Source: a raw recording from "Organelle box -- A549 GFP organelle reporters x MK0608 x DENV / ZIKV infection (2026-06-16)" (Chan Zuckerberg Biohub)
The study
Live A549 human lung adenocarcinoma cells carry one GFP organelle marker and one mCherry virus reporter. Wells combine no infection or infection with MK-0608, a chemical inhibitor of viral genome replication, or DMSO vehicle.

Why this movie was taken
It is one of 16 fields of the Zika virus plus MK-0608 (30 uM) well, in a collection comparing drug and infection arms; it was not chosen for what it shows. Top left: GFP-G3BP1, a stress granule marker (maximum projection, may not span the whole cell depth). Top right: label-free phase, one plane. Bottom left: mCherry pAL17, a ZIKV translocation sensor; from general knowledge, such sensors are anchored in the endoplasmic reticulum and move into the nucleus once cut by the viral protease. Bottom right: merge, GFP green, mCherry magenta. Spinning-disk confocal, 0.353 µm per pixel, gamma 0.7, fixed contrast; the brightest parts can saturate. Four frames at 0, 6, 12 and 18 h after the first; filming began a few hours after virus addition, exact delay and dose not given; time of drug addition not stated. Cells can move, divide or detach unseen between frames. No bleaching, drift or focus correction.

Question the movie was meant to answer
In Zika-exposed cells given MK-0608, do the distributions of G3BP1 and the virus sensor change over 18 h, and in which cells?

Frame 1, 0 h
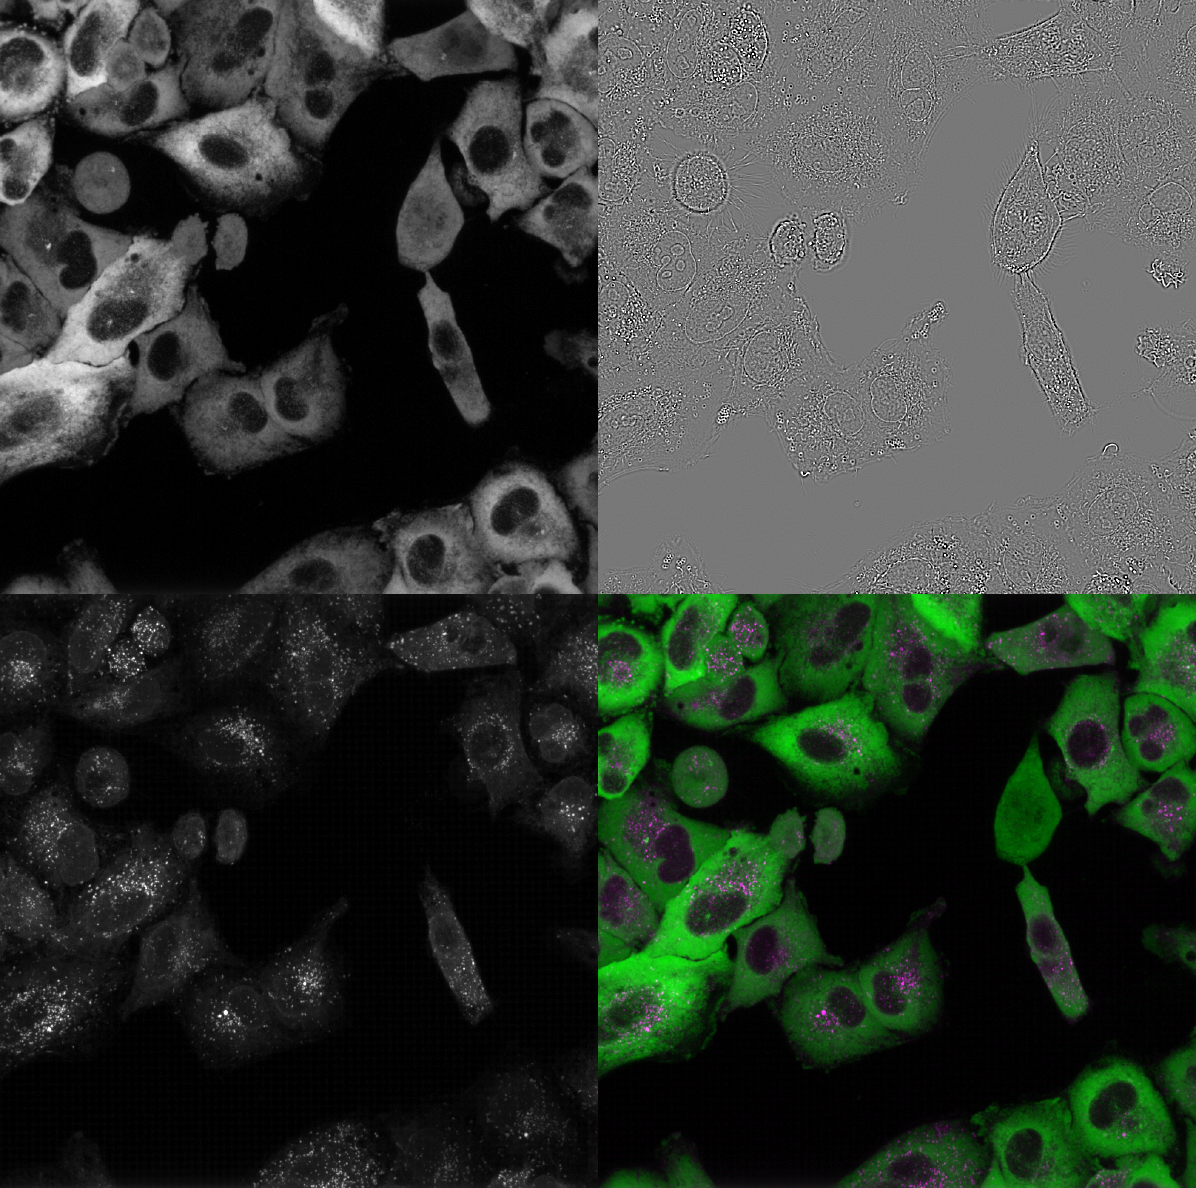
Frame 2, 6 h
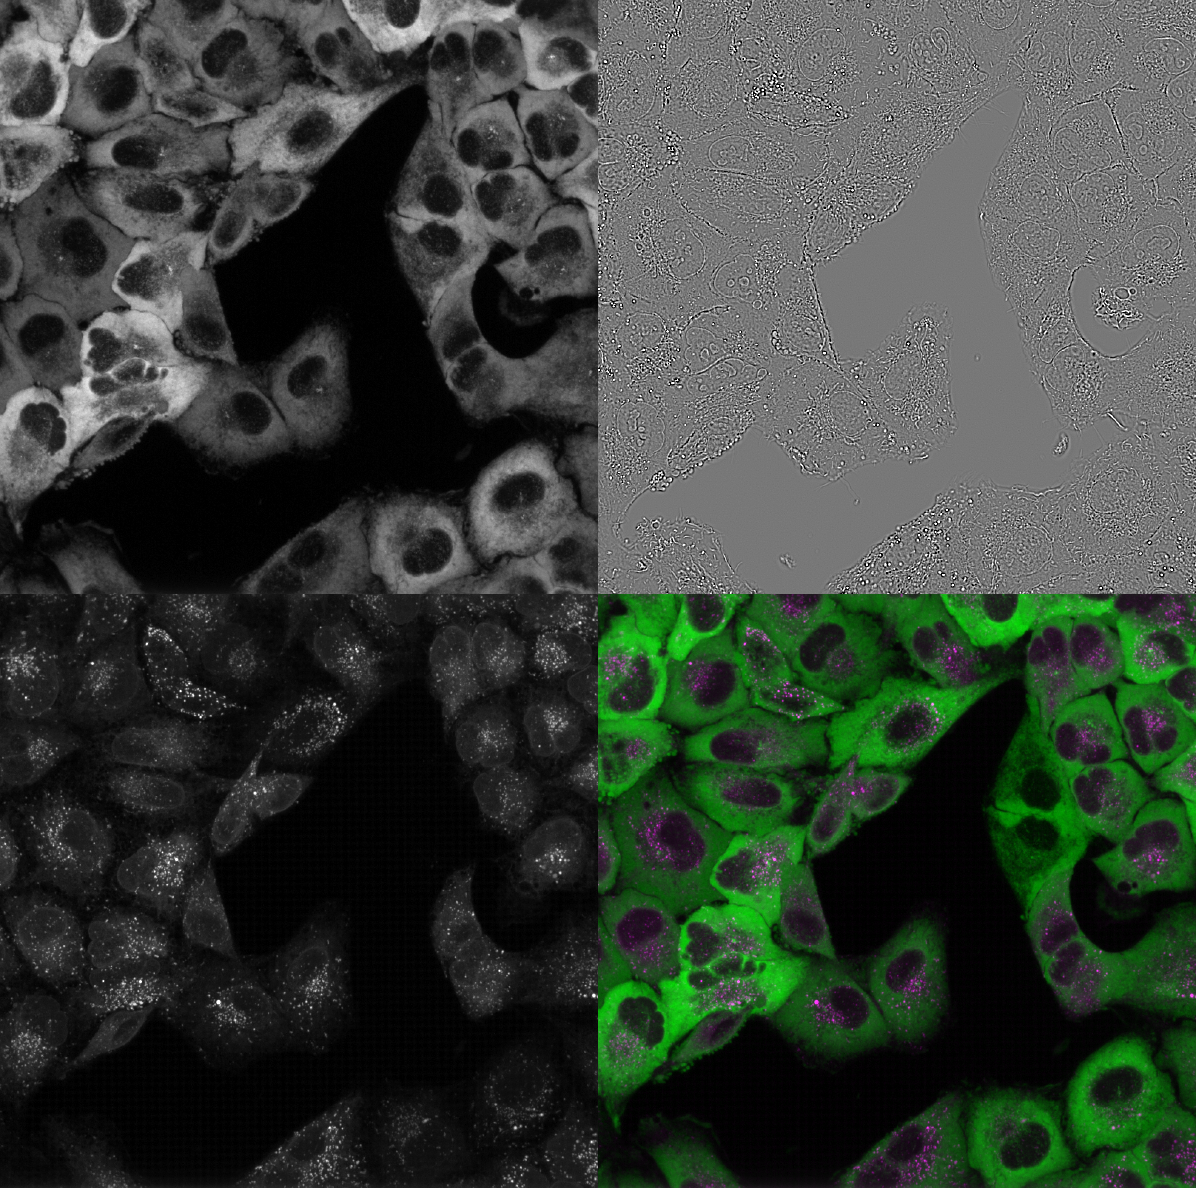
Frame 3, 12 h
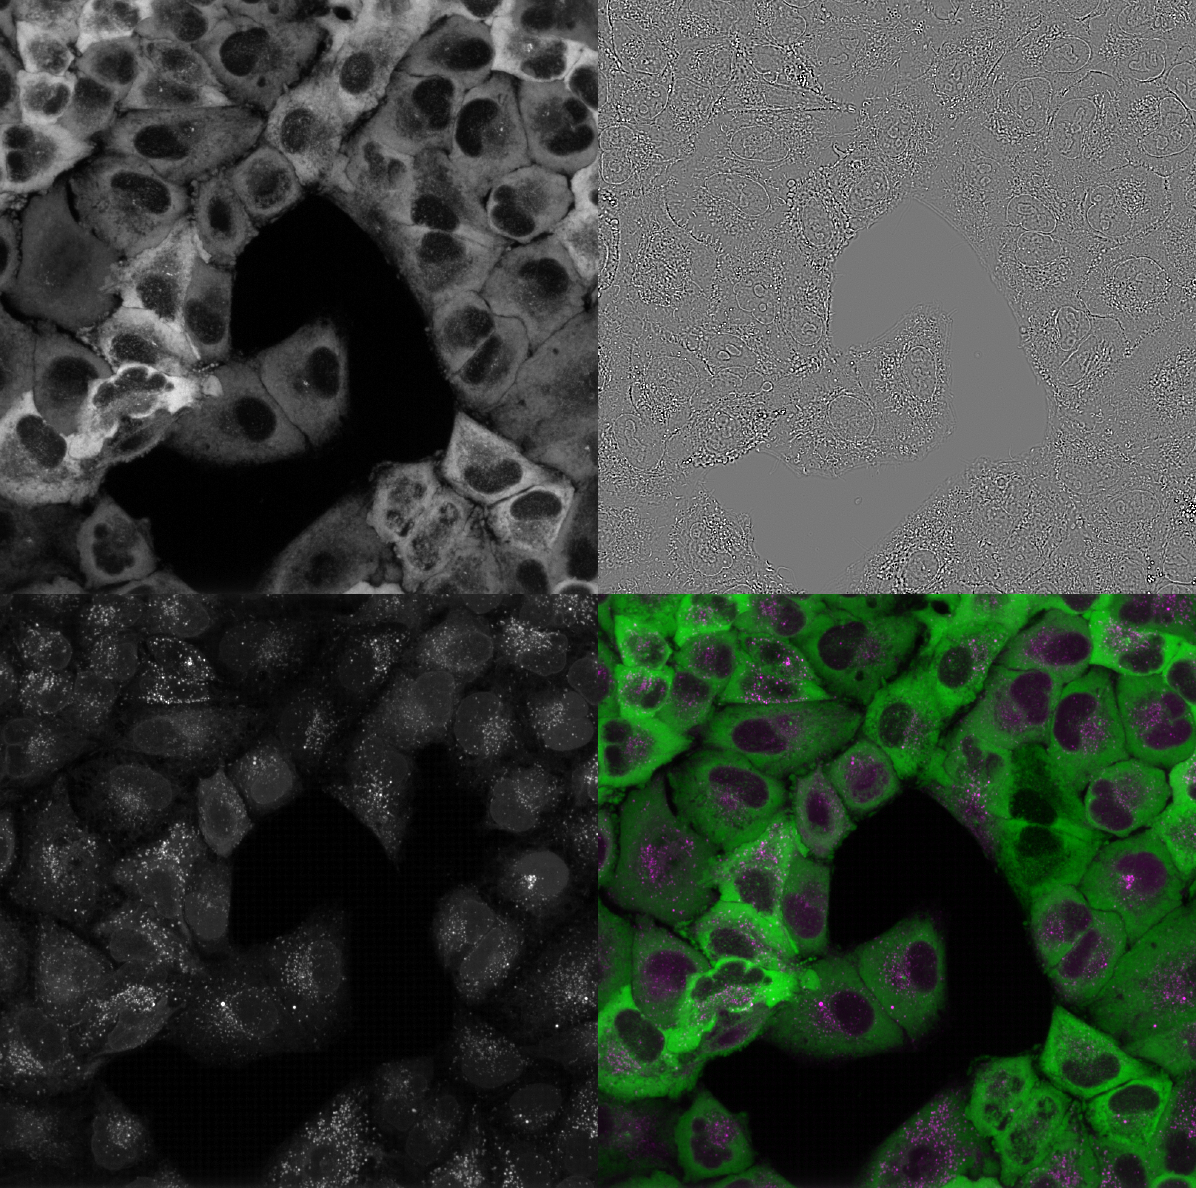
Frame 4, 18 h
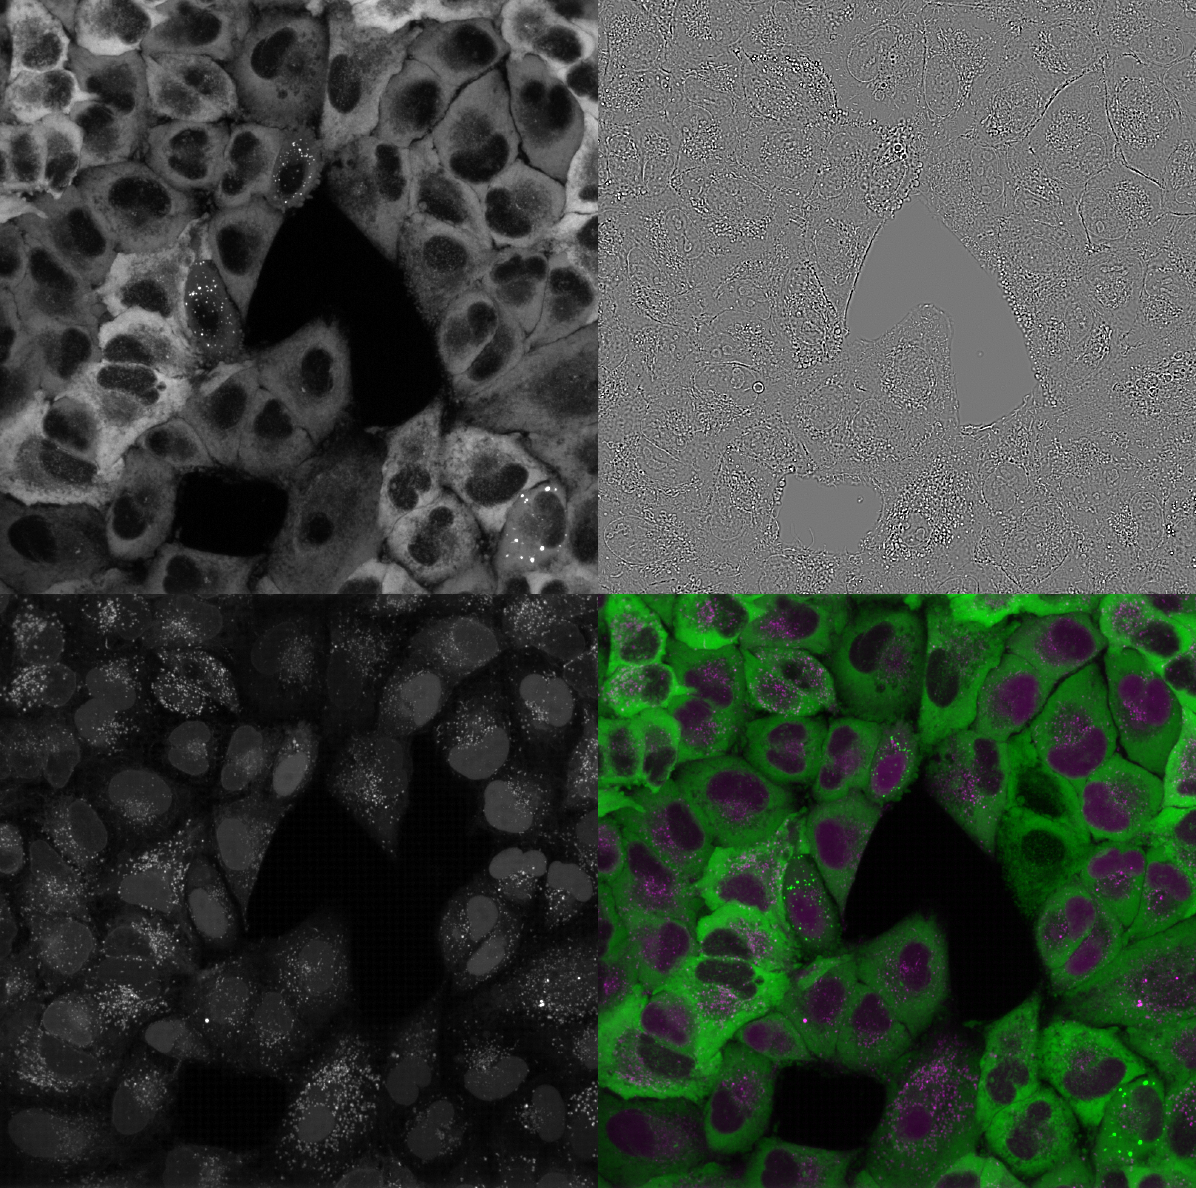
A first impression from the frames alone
Nuclear virus sensor rises late in many cells despite MK-0608, mostly without stress granules. Seen: nuclear sensor is weak through 6 h and visibly stronger in many nuclei at 18 h, while perinuclear puncta persist and G3BP1 stays smooth in nearly all of these cells. The notes give about 14% of measurable nuclei above the uninfected range at 12 h and about 40% at 18 h, with no such rise in uninfected fields. Known: the sensor should release mCherry to the nucleus after viral protease cleavage, which needs viral protein synthesis. Inference: Zika is breaking through partial inhibition or started before effective drug, and cleavage becomes readable before, or without, a G3BP1 stress response. This would separate protease onset from stress onset in the same cells.

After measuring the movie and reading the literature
Zika protease sensor fires late despite antiviral drug
In one well of cells given Zika virus plus a drug against viral genome copying, a sensor of the virus's protein-cutting enzyme moved into 32 of 75 measured nuclei by 18 hours, against 0 of 69 uninfected drug-treated nuclei and 52 of 67 without the drug, and few of the sensor-positive cells had stress granules.

What is missing comes first: there is no cleavage-resistant sensor, no viral antigen stain, one well per arm, and no stated drug timing. The cause is therefore inferred; the redistribution is measured.

The Zika sensor is thought to stay outside the nucleus until the viral protease cuts it; a similar reporter behaves so (PMC9640912). In the main field nuclei are faint early and many are filled at 18 h. After removing objects that an audit showed were not nuclei, positives are 0/17, 4/29, 2/31 and 13/34, and in a second field of the well 0/22, 1/34, 8/42 and 19/41. In the main field the 12 h value is not above control, so the rise there rests on frame 4. Uninfected drug-treated cells end at 0/69. Vehicle-treated infected cells reach 43/67 at 12 h and 52/67 at 18 h. Crowding is similar, and the same projection and processing leave uninfected fields flat, so these do not explain the difference between arms. Nuclear intensity alone is borderline in the main field (p = 0.04 and 0.05) and clearer in the second (p = 0.003 and 0.002).

The simplest reading is that infection proceeds late, or in fewer cells, because MK-0608 blocks incompletely or arrived late. A lower virus input to this well would look the same. Published work gives micromolar potency in Vero cells, with antigen nearly gone at 11 uM and loss of effect when added after about 10 h. That makes late addition plausible but does not prove it. An earlier estimate of a lag of exactly one frame did not survive the cleaned counts.

Few sensor-positive cells in the drug well carry strong G3BP1 puncta: 3/32, or 5/32 with a looser threshold. Sparse granules are ordinary: about 10% of Zika-infected A549 cells at 24 h in fixed samples. Without drug, two of three cells followed by eye were sensor-positive and smooth at 12 h and had granules at 18 h; the third stayed smooth, and some neighbours acquired both within one interval. So the sensor can precede granules in some cells without the drug; order was not traced in the drug well. Whether the drug itself reduces granules at equal sensor level depends on threshold, from p<0.001 to p=1.0, and I do not claim it. The puncta may also be RNase L bodies.

What remains new is modest: a single-cell, live view of incomplete Zika inhibition. Replicate wells, several doses from time zero, a cleavage-resistant sensor, and NS3 and dsRNA staining would decide the rest.

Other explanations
1. Difference in virus input or well, with little drug effect: not testable with one well per arm; 0.25.
2. Translation of incoming genomes alone: would be expected early and weak; a 12-18 h rise argues against it as sole source, not excluded; 0.1.
3. Crowding, drug toxicity, focus, sensor turnover: uninfected+MK fields reach 0.93 and 0.96 coverage v 0.88 (main) and 0.98 (D6_9) at 18 h, yet give 0/69; under 0.03.
4. Projection: the GFP is a maximum projection and the mCherry projection is not stated, so haze or puncta above a nucleus can add to it. I used the 30th percentile, which limits puncta. The same processing gives no rise in uninfected fields, so it cannot explain the group difference; it can blur single cells and granule ownership.
5. Nuclear pore or envelope damage: NS3 can cleave nucleoporins (PMC7354628, abstract only); may aid entry of cut product; 0.05 as main cause.
6. Drug-specific shortage of granules at equal sensor level: 18 settings tried, from 5/32 v 25/43 (p<0.001) to 3/32 v 4/43 (p=1.0). Not established.
7. Puncta may be RNase L bodies, not stress granules (PMC10830107); one marker cannot tell.

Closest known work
Nearest: PMC4862633 (opened). 7-deaza-2'-C-methyladenosine (from general knowledge the same compound as MK-0608) inhibits Zika in Vero cells; EC50 1.3-20 uM by assay; antigen almost completely blocked at 11 uM; addition can wait to about 10 h post infection with little loss, at 178 uM. Same drug and virus; other cell type, bulk endpoints, no live sensor or G3BP1. Left as new: only the single-cell live readout of incomplete inhibition in A549 at 30 uM. The 11 uM antigen result speaks somewhat against simple partial potency.
PMC9640912 (opened): ER-anchored NLS reporter freed by flavivirus protease; nuclear from about 8 h in dengue; cut by expressed Zika protease, not moved by dead dengue protease. No nucleoside drug or G3BP1.
PMC10830107 (opened): A549, 24 h, 10% of Zika-infected cells had stress granules; fixed cells.
PMC6613768 (opened): about 10% of Zika-infected Huh7 cells had TIA-1 granules, 1-25% across markers; fixed, no drug.
PMC10653888 (opened): PKR-dependent eIF2alpha phosphorylation in A549 with Zika; peak at 24 h per abstract.
PMC7354628: abstract only.

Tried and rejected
Exact one-frame lag: withdrawn after the denominator audit.
Drug-specific lack of granules: not robust over 18 settings.
Sensor-negative, granule-positive nuclei would speak against sensor-first order: 16 were scored in drug 18 h and vehicle 12 h fields. Viewing all 16 crops, most were junctions, cytoplasm or puncta on a cell border; three looked like real nuclei with puncta (mCherry 12, 13.7, 26; ratios 1.8, 2.2, 1.9), all just below one cutoff. Also one visible granule cell at lower right of the main field was scored sensor-negative, although its nucleus looks filled in the crop. Vehicle 18 h had 17/40 such objects, not audited.
Loose puncta detector flagged most uninfected cells and was discarded. Viewing other5 failed. Automated tracking not attempted at 6 h gaps. Literature searches for closer work found none.

